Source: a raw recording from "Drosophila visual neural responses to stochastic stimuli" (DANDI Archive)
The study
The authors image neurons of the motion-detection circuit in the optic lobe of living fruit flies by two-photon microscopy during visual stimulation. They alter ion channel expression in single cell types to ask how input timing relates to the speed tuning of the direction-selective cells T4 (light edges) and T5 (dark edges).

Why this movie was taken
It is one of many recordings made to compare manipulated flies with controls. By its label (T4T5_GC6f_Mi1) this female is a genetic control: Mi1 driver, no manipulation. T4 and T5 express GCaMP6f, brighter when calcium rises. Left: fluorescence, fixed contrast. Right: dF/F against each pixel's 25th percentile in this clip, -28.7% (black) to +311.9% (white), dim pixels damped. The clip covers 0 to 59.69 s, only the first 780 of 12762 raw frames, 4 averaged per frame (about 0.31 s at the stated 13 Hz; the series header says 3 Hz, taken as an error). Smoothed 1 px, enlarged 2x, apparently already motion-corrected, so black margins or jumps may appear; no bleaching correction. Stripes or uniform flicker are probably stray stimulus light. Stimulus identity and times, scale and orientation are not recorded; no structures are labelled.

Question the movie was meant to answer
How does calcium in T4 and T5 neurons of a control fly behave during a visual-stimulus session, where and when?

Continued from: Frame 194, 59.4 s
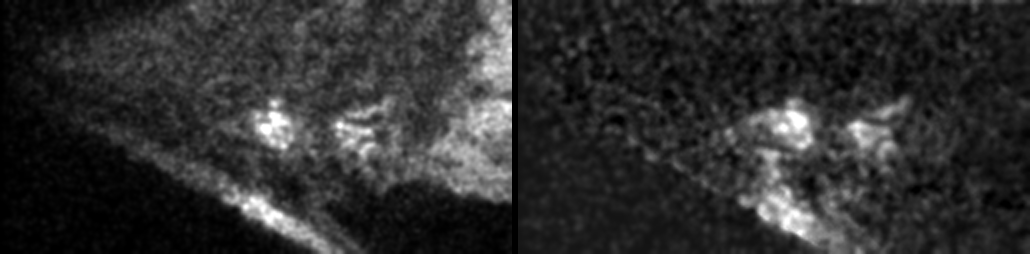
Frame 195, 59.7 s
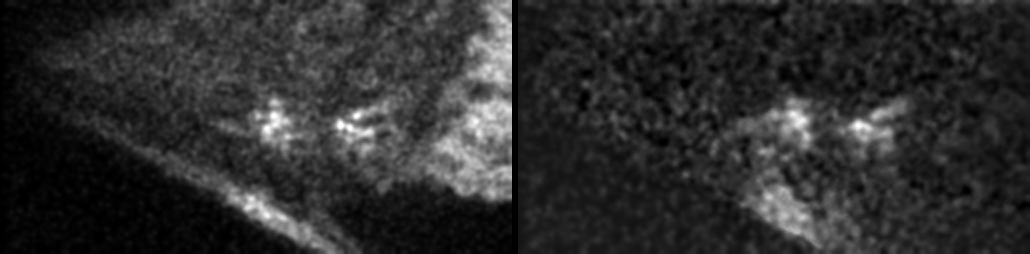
T4 cells at the band and in the wedge patch have probably begun clearing calcium. GCaMP6f in the patch dims within one step, with its brightest beads still in place, and the lower band loses its peaks but stays well above baseline. Band and patch fall together, as they did at 11.4 s and 36.6 s, which again fits a shared local drive ending. Stray light is still rising, so a bright edge has probably left these receptive fields but not yet filled the screen.

Beside the mass, the compact bead and slanting neurite hold most of their signal while the branches below them fade, so the active site is still advancing along the mass and these cells are probably driven later. Such ordered change argues against a uniform focus change, although the patchy bridge breaks up and a small movement may contribute. With no later frames, recovery to rest cannot be confirmed.

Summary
T4 and T5 compare light-edge or dark-edge inputs from neighbouring points in space, and calcium enters when motion brings these inputs in the right sequence. In this control fly most of the presumed lobula plate wedge stayed near baseline, while local GCaMP6f signals travelled through it in five episodes: about 8.6–12.6, 21.5–26.8, 33.2–37.5, 46.2–48.6 and 57.8 s to the end.

Stray light in tissue-free areas probably reports the screen. It rose from about 8.6, 32.6 and 56.6 s and fell from about 21 and 44.6 s, a cycle of about 24 s, with steady bright or dark spells between. Every episode fell in a change, and the cells were quiet in the steady spells. The first, third and fifth came with brightening and are probably T4 responses; the second and fourth came with darkening and are probably T5. A lower-wedge patch and the lower thin band rose together only during brightening (near 11, 35.7 and 59 s), so the band is probably medulla layer 10 with its T4 dendrites.

Activity advanced along the bright mass in order, most clearly from 21.8 to 26.2 s, and in the opposite direction from 46.5 to 47.7 s. Sites faded largely in place within about a second. Small tissue shifts added thin border lines.

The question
The movie answers it well for where and when: calcium is low under a steady screen and rises locally, in retinotopic order, while the screen brightens or darkens. The best evidence is the sweep at 21.8–26.2 s and the match between episodes and stray light. Several other flies in the same data set show the same brightening and darkening at nearly the same times, so a shared stimulus explains the schedule better than brain movement. In related work T4/T5 sessions began with bright and dark edges moving in four directions (PMC13211874), and full-field flashes hardly drove these cells.

The stimulus itself is not recorded, so moving edges, their direction and the T4/T5 labels are inferences. The clip cannot give direction or speed tuning. Depth shifts are not excluded, although in-plane movement was small. The weak streak at 45.2 s is ambiguous, and no manipulated fly is compared.

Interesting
1. *Band for light edges only.* The thin band rose strongly in all three brightening episodes and not measurably in either darkening one. This suggests a T4 dendritic layer. Confidence is moderate to high for the pattern, moderate for the identity. Test with a medulla marker or T4-only and T5-only GCaMP6f.

2. *Opposite sweeps in neighbouring strips.* During darkening, activity ran one way at 22–26 s and the other way at 46–48 s, in a strip slightly farther from the mass. These may be T5 subtypes in adjacent lobula plate layers seeing edges that move in opposite directions. Confidence is moderate, with one example of each. Align the full recording to the stimulus log and map direction preference for each terminal.

3. *A slow, weak response in the mass.* Its lower part rose about 16% near 12.9 s and its upper part about as much near 26–27 s, each beside the site active just before, and each faded over a few seconds. Cell bodies of the driven neurons would behave this way. Confidence is low to moderate, since the other episodes gave little. Test with a nuclear marker and a depth stack.

